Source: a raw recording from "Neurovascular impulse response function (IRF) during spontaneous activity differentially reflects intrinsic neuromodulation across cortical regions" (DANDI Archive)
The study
The authors use widefield imaging of the dorsal cortex in awake, head-fixed mice to ask whether the coupling between spontaneous neuronal activity and haemodynamics depends on neuromodulation. Pupil size, whisking and body movement track arousal.

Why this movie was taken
It is one of many resting-state recordings, not chosen for what it shows, so it may be uneventful. Female Thy1-jRGECO1a mouse with a GRAB-NE sensor; windows over both hemispheres, anterior up (the picture may be rotated or mirrored). Three panels show the same field: left, neuronal calcium (jRGECO1a); middle, norepinephrine (GRAB-NE); right, total haemoglobin (blood volume, from reflectance). Grey is change from each pixel's clip median: brighter is more, darker is less; outside exposed cortex is black. 181 frames cover 0 to 54 s, 0.3 s apart; the middle and right panels have every second frame interpolated. No stimulus. Pupil (recording median 32% of eye diameter) averaged 45% at 16-18 s and 42% at 18-20 s, otherwise 30-39%; whisking and movement were logged too. Single cells are not resolved. Fluorescence was corrected for haemoglobin absorption, but vessel artefacts can remain; motion and bleaching were not corrected for this clip. Images are smoothed; scale not recorded.

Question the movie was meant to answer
How do neuronal calcium, norepinephrine and blood volume vary over time and across the cortex at rest, and how do they relate to each other and to arousal?

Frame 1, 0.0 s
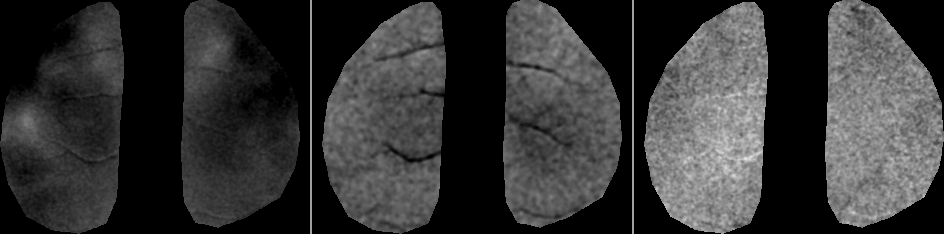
The dorsal cortex of an awake mouse is running without a stimulus, and three linked signals are followed through windows over both hemispheres. Excitatory, mainly pyramidal, neurons carry jRGECO1a, so each pixel pools calcium from many cell bodies, dendrites and axons. Norepinephrine, read by GRAB-NE, comes from locus coeruleus axons that branch across the whole cortex and fire more with arousal. Total haemoglobin reports blood volume, set mostly by arterioles. In other work, active neurons and astrocytes dilate arterioles within about a second or two, whereas norepinephrine can constrict them, so the same neuronal activity could yield different blood responses as arousal changes. That interplay is what the recording can test.

At this moment much of the cortex is in a low-calcium phase, with local populations still active: a lateral focus, probably somatosensory, in one hemisphere and an anteromedial patch, probably frontal motor cortex, clearer in the other. Activity is therefore regional and not fully mirrored. Norepinephrine is fairly even, slightly dimmer centrally, with no sign of a local release site; the dark branching lines are probably residual vessel artefact. Blood volume is close to its clip median, somewhat higher in central cortex of the hemisphere with the lateral focus and lower frontally. The lateral focus itself has no extra blood yet.

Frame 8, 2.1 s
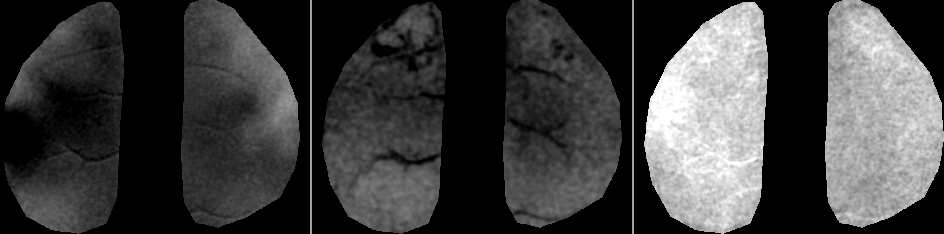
Lateral cortex, probably sensorimotor and somatosensory, has fired a roughly one-second burst in both hemispheres, with a blood volume rise following. Calcium rises first in paired anterolateral patches, then further back along the lateral edge. It peaks near 1.2 s, more strongly on the side with the early focus, and by 2.1 s has fallen to a deep low there while the opposite focus lingers. The near-mirror pattern suggests callosal or shared thalamic drive and tempers my earlier emphasis on asymmetry.

Total haemoglobin climbs clearly by 1.8 s, most over the more active lateral cortex. That order and place fit arteriolar dilation driven by local activity, although the rise also spreads well beyond the focus.

GRAB-NE falls by about 1.2 points between 0.6 and 1.2 s, before haemoglobin has risen, so blood absorption cannot have started the dimming. No norepinephrine surge accompanies the burst; norepinephrine may instead be falling, which would release arterioles and could help the blood response spread. The sharp frontal dark patches are probably vessel or motion artefact, and haemoglobin may deepen the dimming later.

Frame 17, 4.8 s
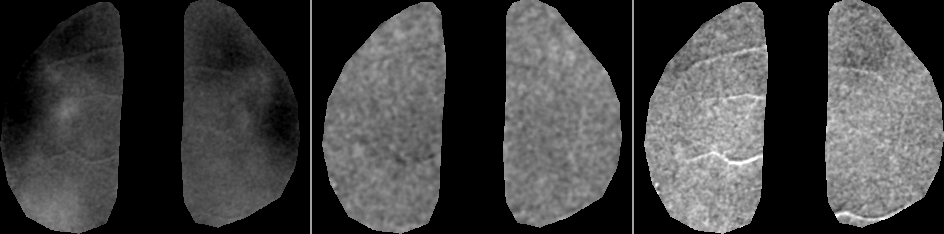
Blood volume now drains back after the first burst while neurons keep firing in brief, shifting patches. Total haemoglobin stays high to about 3.0 s, then falls across both hemispheres and is lowest frontally at 4.8 s, as expected if arterioles regain tone once the drive ends. The bright branching lines that remain follow large surface vessels; slight motion could produce them.

Calcium recovers from the lateral low, flares in small anterolateral foci near 3.0 s, then rises around 3.9 s in more medial cortex, probably limb sensorimotor, more strongly in one hemisphere. That burst largely fades within 0.3 s. Paired anterolateral foci return at 4.5 s with a lateral patch on one side, and lateral cortex is quiet on both sides by 4.8 s, leaving one small central focus. No separate blood response is visible yet.

GRAB-NE bottoms near 3.0 s and gains about 2 points by 4.8 s as haemoglobin falls by 0.9 uM. In a control mouse whose mutant sensor ignores norepinephrine, fluorescence shifted only about 0.2% per uM of haemoglobin, so absorption of that size would explain little of this recovery. Rising norepinephrine could be helping to constrict arterioles. The fading dark vessel lines are still artefact, since the mutant sensor shows such lines too.

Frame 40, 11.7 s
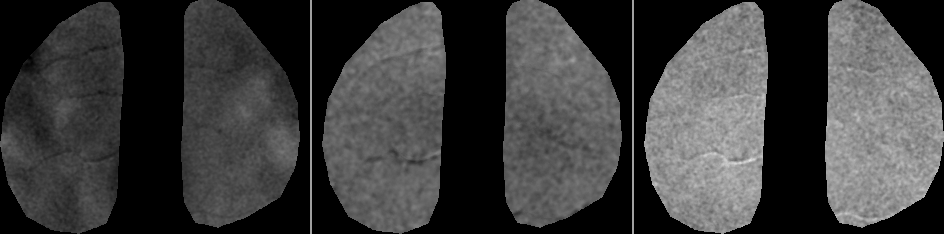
Blood volume swings across the whole cortex while neuronal activity stays patchy. By 6.0 s total haemoglobin has risen, most in central cortex of the hemisphere that held the small focus at 4.8 s. This is probably the delayed arteriolar response I had not yet seen, although lateral cortex there is also active by then. Haemoglobin then falls deeply in both hemispheres at 7.2 s and is high again at 8.4 s. A change that broad and fast suggests shared control of vascular tone, or systemic pressure, added to local drive.

Calcium shifts posteriorly at 7.2 s, dips widely at 8.4 s, then flares at 10.5 s in mirrored anterolateral and posterolateral foci, again suggesting callosal or common thalamic input. No blood volume surge has followed by 11.7 s.

GRAB-NE opposes these swings and tends to move first. It peaks at 6.6 s, about 0.6 s before the haemoglobin trough, and is lowest at 9.0 s, when haemoglobin is already easing. Absorption would act without delay, so changing norepinephrine that constricts and then releases arterioles is a better fit, with the pupil unremarkable. Brief changes of about 1% also occur in the mutant sensor, so each single swing remains uncertain, and the flipping vessel contrast is artefact.

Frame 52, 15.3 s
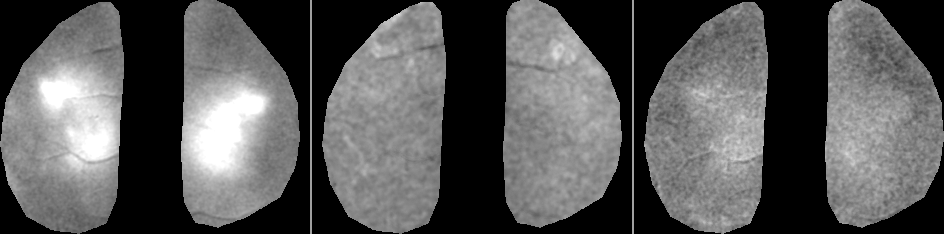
Neurons in paired sensorimotor regions now fire two successive bursts, the second much stronger, while the mouse moves more than usual: logged body movement averages 2.3 mV over 12-16 s against a recording median of 1.7. In each hemisphere calcium rises in an anterolateral and a more posteromedial focus, probably forelimb and hindlimb territories. It peaks near 12.9 s, fades by 14.1 s, returns first in one hemisphere at 14.7 s and floods both by 15.3 s. Callosal or shared thalamic input accompanying movement could recruit these sites together.

Blood volume had risen broadly by 12.0 s, just ahead of the first burst, so that rise is not its response. By 13.5-14.1 s it is concentrated over the active region in both hemispheres, more clearly in one, while frontal cortex drains. This is the clearest local match yet, fitting arteriolar dilation about a second after the first burst. By 15.3 s it is declining; a response to the second burst would still be to come.

GRAB-NE climbs by 1.6 points from its 12.0 s low to 12.6 s, while haemoglobin hardly changes, and is brighter still from 14.4 s. Locus coeruleus output is therefore probably rising from the first burst on, ahead of the pupil dilation logged at 16-18 s; in other mice noradrenergic axons lead the pupil by about a second (PMC5105162). The sharp frontal rings are probably vessel artefacts.

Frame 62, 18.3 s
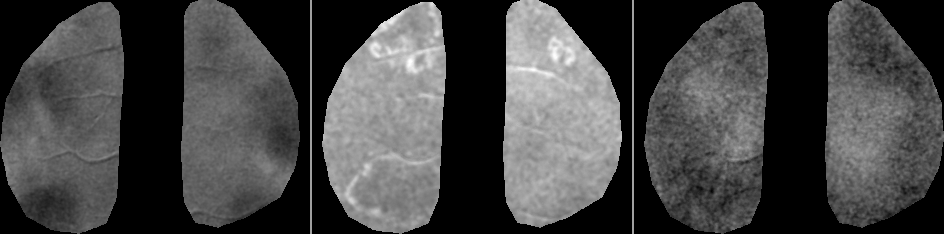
The cortex enters an arousal episode, and norepinephrine now rises convincingly. GRAB-NE brightens across both hemispheres by 15.9 s, peaks at 16.2 s and stays raised at 18.3 s, alongside the dilated pupil logged from 16 s. It remains bright at 16.8-17.4 s even as central haemoglobin rebounds, so absorption alone cannot explain it. This supports the earlier suspicion of rising locus coeruleus output. The extreme midline peak and sharp vessel edges suggest that movement adds artefact.

The paired sensorimotor populations dim at 15.9 s, fire strongly again at 16.2 s, then fade by 17.7 s. By 18.3 s calcium is low widely, deepest in lateral and posterolateral patches, while norepinephrine persists, so the two signals separate.

Blood volume drops sharply in frontal cortex at 16.2 s, strengthens over the active regions at 16.8-17.4 s, then drains. Local dilation set against norepinephrine-driven constriction elsewhere would give this pattern, though movement-related pressure changes could contribute.

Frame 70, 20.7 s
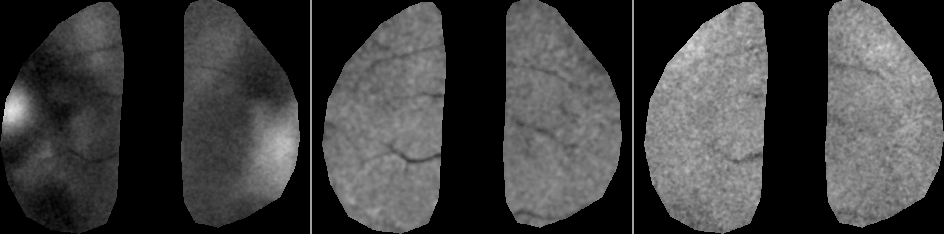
The arousal episode subsides and cortical activity returns to local bursts, while blood volume rebounds almost everywhere to near its median. GRAB-NE, bright at 18.6 s, has more than halved by 19.8 s, when total haemoglobin is at its lowest. Absorption should then be weakest, so norepinephrine is probably truly falling as locus coeruleus output wanes. It holds at that level to 20.4 s while haemoglobin climbs by 0.9 uM, which argues against strong absorption, and is dropping again at 20.7 s.

Neurons become active laterally on both sides by 19.2 s and in mirrored anterolateral foci at 19.8 s. By 20.7 s strong lateral bursts, possibly in whisker cortex although logged whisking is low, stand out against widespread low calcium. The burst is compact in one hemisphere and broader in the other.

Blood volume loses its central concentration, then rises from 19.8 to 20.4 s, before those strongest bursts. Its anterolateral emphasis may be a response to the 19.8 s foci, but its breadth suggests added relief from norepinephrine-driven constriction or a systemic pressure change.

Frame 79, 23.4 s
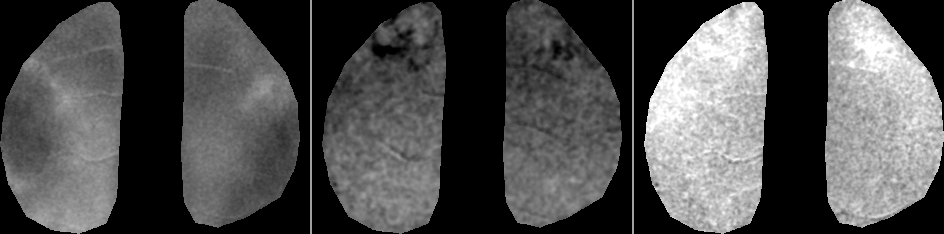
Sustained lateral activity is now followed by the broadest blood volume rise since the arousal episode. Neurons in lateral, possibly whisker, cortex stay active on both sides from 20.7 to about 22.5 s, shifting within their territories. Paired frontal populations join by 21.6 s and are strong at 22.5 s, perhaps through sensorimotor connections. Both regions fade by 22.8 s; lateral cortex is low in both hemispheres at 23.4 s, while more medial and posterior calcium recovers.

Total haemoglobin first dips slightly, then rises at 22.2-22.8 s, with clear lateral emphasis over the bursting sites. This fits local arteriolar dilation after a one-to-two-second delay. By 23.4 s the rise fills both hemispheres, outlasting and outspreading the neuronal burst, so upstream dilation or systemic pressure probably contributes.

GRAB-NE falls by about 2 points from 20.7 s or slightly before to a low at 22.2-22.8 s, mostly while haemoglobin is still near its median, and then recovers by 23.4 s while haemoglobin climbs. Blood-volume absorption predicts neither step, so norepinephrine is probably falling first, and its low may have permitted the broad dilation. The frontal dark patches coincide with vessel-rich blood signal and remain probable artefacts.

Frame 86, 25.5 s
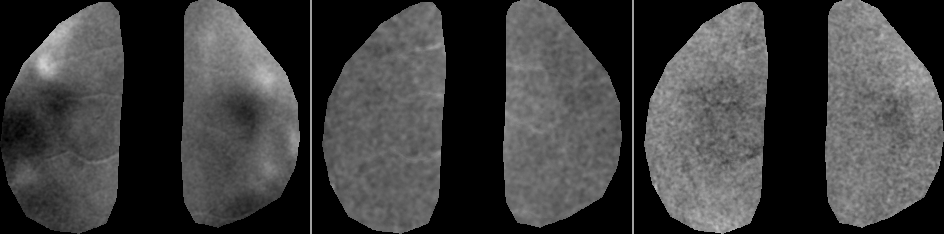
Blood volume drains from both hemispheres as arterioles probably regain tone, while neurons start new, spatially restricted bursts. Total haemoglobin is still high at 24.0 s, falls sharply by 24.6 s and is lowest in central cortex at 25.5 s. That central trough partly overlaps populations whose calcium has been low since 24.9 s, most closely in one hemisphere, so weaker local drive may deepen a widely shared decline.

Paired anterolateral foci fire at 24.0-24.6 s as posterior calcium falls, fade at 24.9 s and return at 25.5 s. Between these bursts, one hemisphere activates alone in lateral and frontal cortex at 25.2 s, so bilateral coupling is intermittent. Blood volume has not surged over the anterolateral foci, though it falls less there than centrally.

GRAB-NE stays within about half a percent of its median throughout, while haemoglobin falls by about 1.3 uM. Neither a norepinephrine surge nor strong absorption is therefore evident, and noradrenergic constriction need not explain this drain. Only the frontal dark patches vanish as haemoglobin clears, which fits vessel artefact confined to those sites.

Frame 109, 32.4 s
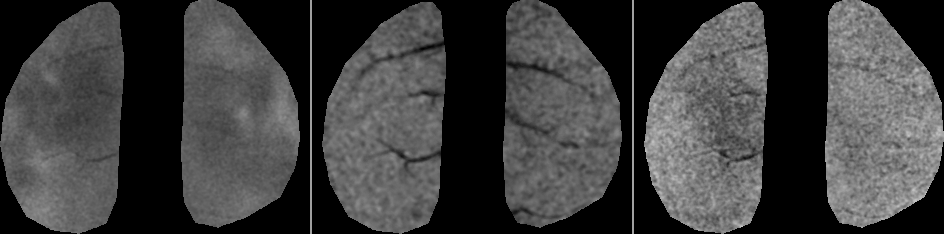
Blood volume shifts here from following local neuronal activity to swinging across the whole cortex. The anterolateral foci of 25.5 s strengthen at 26.1 s and are followed by higher total haemoglobin over frontal and anterolateral cortex at 26.7 s, the delayed response I had not yet seen. Posterior populations active at 26.7 s, alongside a one-sided central focus, likewise precede a mild posterior rise at 27.6 s. Both fit arteriolar dilation roughly a second after firing.

At 28.5 s lateral cortex fires a brief, strong burst in both hemispheres, joined by frontal cortex mainly in one. Total haemoglobin, low at 28.8 s, begins rising with a lateral emphasis by 29.4 s and is very high in both hemispheres at 30.0 s, so local dilation probably starts this swing. Its spread beyond the burst and its deep reversal by 31.8 s suggest shared vascular tone, systemic pressure or movement as well; paired dark and bright vessel edges indicate brain shift.

GRAB-NE is dimmest at 29.4 s, before the haemoglobin peak, and brightest at 31.2 s, before the trough. Falling and then rising norepinephrine would relax and constrict arterioles in that order, whereas absorption should show no lead, although marked pupil dilation is absent. By 32.4 s, calcium is fairly even and blood volume recovers laterally but stays low centrally in one hemisphere.

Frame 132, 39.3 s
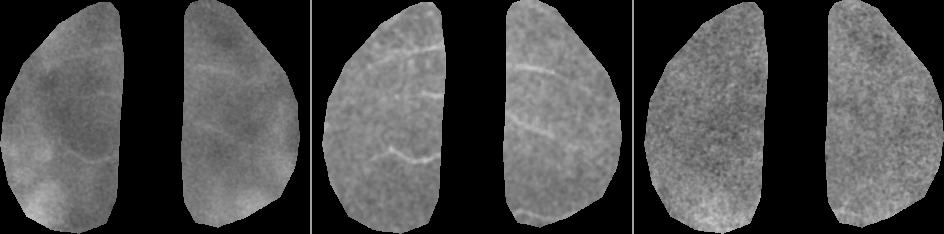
Nearly the whole dorsal cortex now activates together, yet only a modest blood volume rise follows. At 33.6 s calcium is high in both hemispheres, especially medially, while posterolateral patches stay low; shared thalamic or arousal-related input could recruit so wide an area. Calcium has subsided by 34.8 s, when total haemoglobin is raised throughout by about 0.3 uM, fitting a weak widespread dilation about a second later.

Local drive does not explain the larger swings. Haemoglobin falls deeply by 36.0 s despite paired posterolateral foci, then has risen everywhere by 37.2 s although only restricted foci were active at 36.9 s. Broader calcium activity follows at 37.5 s, and paired sensorimotor populations fire strongly at 38.4 s, but blood volume drains after that burst and is falling at 39.3 s. Shared vascular tone or systemic pressure probably dominates here.

GRAB-NE dims by 34.8 and 37.8 s, at or just before the haemoglobin peaks, then climbs by nearly 2 points to 39.3 s. It is brighter then than at 36.0 s, although haemoglobin was lower at 36.0 s, so absorption predicts the wrong order. Norepinephrine probably rises with the 38.4 s burst and could oppose its dilation, without marked pupil dilation; bright vessel lines keep some artefact possible.

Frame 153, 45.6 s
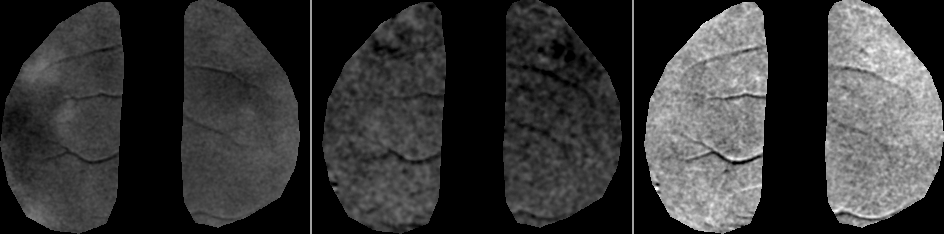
Lateral cortex, possibly whisker-related although logged whisking is not raised, fires a strong mirrored burst, followed by one of the clearest local blood responses. Calcium is strong on both sides at 40.2 s and is deeply low there by 41.4 s, when total haemoglobin has begun rising laterally, most clearly in one hemisphere, while central cortex remains low. Arteriolar dilation about a second after firing fits.

By 42.0-42.6 s the rise fills both hemispheres. Paired central sensorimotor populations then fire at 42.9-43.2 s, but blood volume drains through and after this burst to a deep low at 44.4 s, and returns by 45.6 s. Frontal and lateral neurons, stronger in one hemisphere at 44.4 s, could contribute to this second rise, but its breadth again suggests shared vascular tone or systemic pressure. Paired vessel edges indicate brain shift.

GRAB-NE opposes both swings and gains about a point after the central burst, peaking at 43.8 s, before the haemoglobin trough, so norepinephrine-driven constriction may be overriding local dilation. It is much dimmer at 45.6 s than at 42.6 s despite less haemoglobin, suggesting lower norepinephrine; however, calcium also dims broadly, so a shared motion artefact remains plausible.

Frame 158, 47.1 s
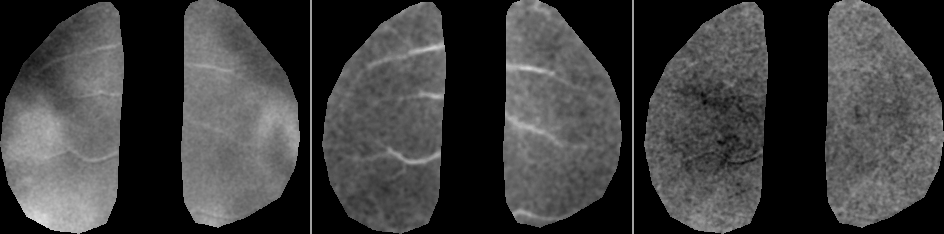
Blood volume drains across both hemispheres while lateral neurons begin a new mirrored burst. Total haemoglobin rises to 46.2 s, then falls within about 0.6 s and is lowest in central cortex of one hemisphere, where fine dark branches suggest that small surface vessels hold less blood. Arterioles probably regain tone there, and the widely low calcium near 45.6 s may have reduced their drive, though the breadth again points to shared tone or pressure.

Brief lateral and anterolateral foci at 45.9-46.2 s give way to a lateral low by 46.5 s. One lateral region, possibly whisker cortex, then fires at 46.8 s, and its counterpart joins strongly at 47.1 s. That lag is too long for simple callosal conduction, so common input or slower recruitment is likelier. Any blood response is still to come.

GRAB-NE climbs steadily from its 45.6 s low to near its median at 47.1 s. The climb begins while haemoglobin is still rising, which absorption does not predict, so norepinephrine is probably recovering rather than surging. GRAB-NE is still low at 46.2 s after calcium has recovered, so the low is not just an artefact shared by both sensors. The frontal dark patches vanish with haemoglobin and remain vessel artefact.

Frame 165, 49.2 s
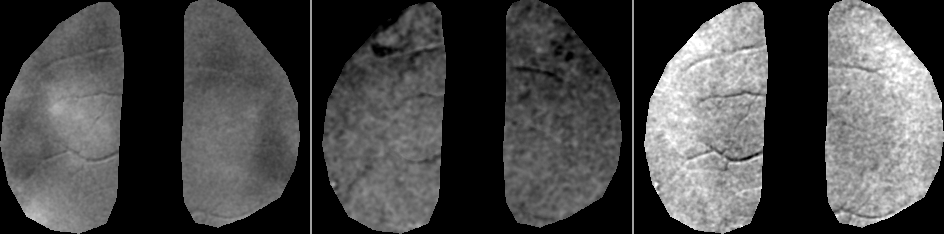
Lateral cortex now gets the blood response that was still to come, and blood volume then spreads across both hemispheres. After the 47.1 s burst, lateral neurons keep firing in shifting patches to about 48.3 s. Total haemoglobin is lowest near 47.4 s, begins rising along the lateral side by 47.7-48.0 s and is clearly high there by 48.9 s, while central cortex of one hemisphere stays depleted. This lateral-first order fits arteriolar dilation within about a second of local firing.

Calcium flares in paired anterolateral foci at 48.3 s, leaving lateral lows by 48.6 s, then shifts to paired, more medial populations at 48.9 s; by 49.2 s activity persists mainly in one hemisphere. Central cortex fills by 49.2 s, too soon for those medial foci to be the likely cause, so upstream dilation or systemic pressure probably contributes.

GRAB-NE shows no surge. It is slightly above its median at 48.0 s and has lost 0.7 points by 48.6 s, before most of the haemoglobin rise, so a fall in norepinephrine may come first and permit the broad dilation. Its central dimness in one hemisphere and the returning frontal dark patches follow vessels and are probably artefact.

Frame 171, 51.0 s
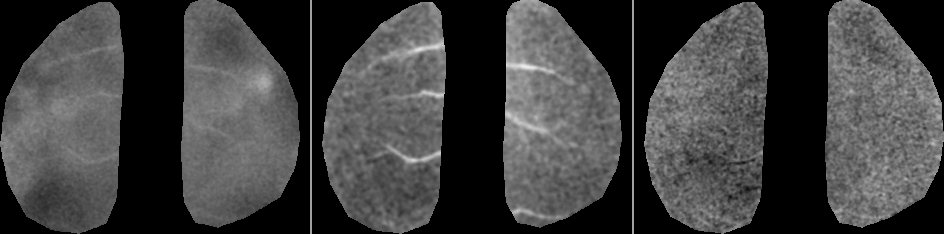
Paired sensorimotor populations fire one of the stronger mirrored bursts of the clip, yet blood volume drains through it instead of rising. Logged body movement averages 2.2 mV over 48-50 s, above the recording median of 1.7, so movement probably accompanies the burst. Calcium activity, mainly one-sided at 49.2 s, recruits central cortex of both hemispheres by 49.5 s and peaks at 49.8 s, with anterolateral and smaller posterolateral foci, so it was the leading edge of a bilateral event. The burst fades sooner in the second hemisphere; the first keeps an anterolateral focus to about 50.4 s. By 51.0 s a small focus remains only in the opposite anterolateral cortex.

Total haemoglobin eases to a moderate level between 49.5 and 50.4 s, then falls quickly, lowest in central to posterior cortex of one hemisphere. No net dilation is visible 1.2 s after the peak; a shared loss of vascular volume may mask it, or it may come later.

GRAB-NE gains about a point from 49.2 to 50.4 s, before the quick drain, then stops brightening while haemoglobin plunges. Absorption predicts the reverse order, so a modest norepinephrine rise with the burst could be aiding constriction, although a change this small is within the swings of a norepinephrine-insensitive sensor.

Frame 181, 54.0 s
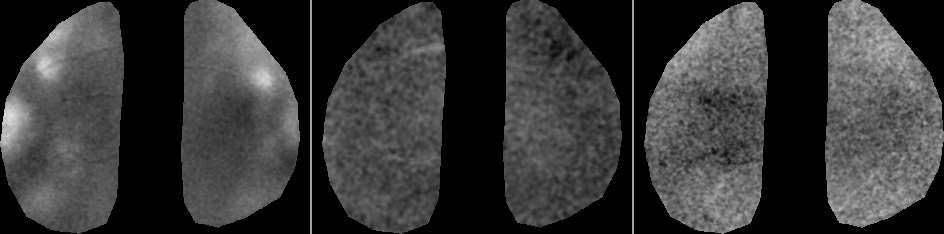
Lateral cortex, possibly whisker-related, fires a strong mirrored burst with frontal activity at 51.6 s while blood volume is still falling. Calcium holds on in lateral and central patches at 51.9 s and flares again frontally on both sides and laterally in one hemisphere at 52.2 s. It then drops deeply along both lateral edges by 52.5 s and is low almost everywhere at 53.1 s. GRAB-NE stays moderate then and haemoglobin is not high, so this is probably a real lull rather than absorption. Posterolateral populations restart at 53.4 s, and strong anterolateral foci by 53.7 s, joined laterally by 54.0 s.

Total haemoglobin bottoms at 52.2 s, at the deepest level of the clip, then refills frontally and laterally from 52.5 s, fitting dilation about a second after firing. Central cortex stays depleted, most clearly in one hemisphere, so no net filling follows the 49.8 s burst.

GRAB-NE jumps by 1.75 points to its second-highest peak at 51.6 s, one sample before the haemoglobin trough, and is back near its median by 52.8 s. The peak is above the range of a norepinephrine-insensitive control sensor, so a brief norepinephrine rise that deepens constriction is likely. Vessel artefact is also strongest here and the pupil shows no marked dilation, so its size is uncertain.

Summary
In the resting cortex, pyramidal neurons fire in local, often mirrored bursts, arterioles set blood volume, and locus coeruleus axons supply norepinephrine with arousal. In other work, neuronal activity dilates arterioles while norepinephrine can constrict them.

Lateral, probably somatosensory, populations burst repeatedly (1.2, 20.7-22.5, 28.5, 40.2, 47.1 and 51.6 s), and lateral cortex then gained blood relative to the rest within about 0.6-1.5 s. Whisking was not raised at most of these times. Paired sensorimotor populations fired at 12.9 s and more strongly at 15.3-16.2 s, with raised body movement at 12-16 s. Norepinephrine rose broadly, peaking near 16.2 s with the pupil dilation, while frontal blood volume fell and active regions gained blood at 16.8-17.4 s. This resembles a proposed redistribution of flow to active areas (PMC12516802). Norepinephrine waned by 19.8 s, and blood volume rebounded.

Blood volume also swung across both hemispheres (7.2-8.4, 30.0-31.8 and 36.0-37.2 s), beyond what local activity explains. Sensorimotor bursts at 38.4, 42.9 and 49.8 s were followed by drains. Shared vascular tone, systemic pressure, movement or norepinephrine could contribute. At 54.0 s lateral foci were active while central cortex remained depleted.

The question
The movie answers partly. Calcium is the most regional signal: the field average carries about 65% of its variance, against about 80% for norepinephrine and blood volume. Once that shared part is removed, blood volume follows local calcium by 0.6-1.2 s (correlation about 0.4), and three other recordings show the same (0.5). The shared part behaves oppositely here: field-wide blood volume falls 1-2 s after calcium rises (-0.5), whereas in those recordings it rises. GRAB-NE follows calcium and opposes haemoglobin (-0.6), leading it by up to 0.6 s. A mutant sensor gave a weaker, unlagged relation (-0.3, about 0.2% per uM against 0.8-0.9), so residual absorption of that size is not enough, although one control mouse cannot exclude it. Pupil links mainly to the one episode at 15.9-18.3 s, while movement tracks central calcium (0.6). In other mice, a global haemodynamic component follows the pupil (PMC4922613). One 54 s clip cannot show that norepinephrine changes the coupling; that needs lagged models across many recordings, with whisking and movement included.

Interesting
1. Similar sensorimotor bursts had different vascular outcomes: local filling after 12.9 s, but draining after 38.4, 42.9 and 49.8 s, each time with GRAB-NE rising before the haemoglobin trough. Norepinephrine or prior vascular tone may gate dilation. Confidence is moderate for the contrast, low for the cause. Sort many matched bursts by prior haemoglobin and norepinephrine, then repeat under adrenergic blockade.

2. Lateral calcium often fell deeply after bursts (2.1, 23.4, 41.4 and 52.5 s). This could be inhibition or a synchronous down state, although absorption could deepen it. The lows recurred clearly; the mechanism is uncertain. Electrophysiology, with imaging of a calcium-insensitive red fluorophore, would separate these.

3. Mirrored activity was intermittent: one hemisphere activated alone at 25.2 s, and lateral cortex led its counterpart by one frame at 46.8-47.1 s. Hemispheric recruitment may depend on common input or local excitability. Confidence is moderate for the asymmetry, low for the lag, given 0.3 s sampling. Faster imaging, with callosal silencing, would test it.

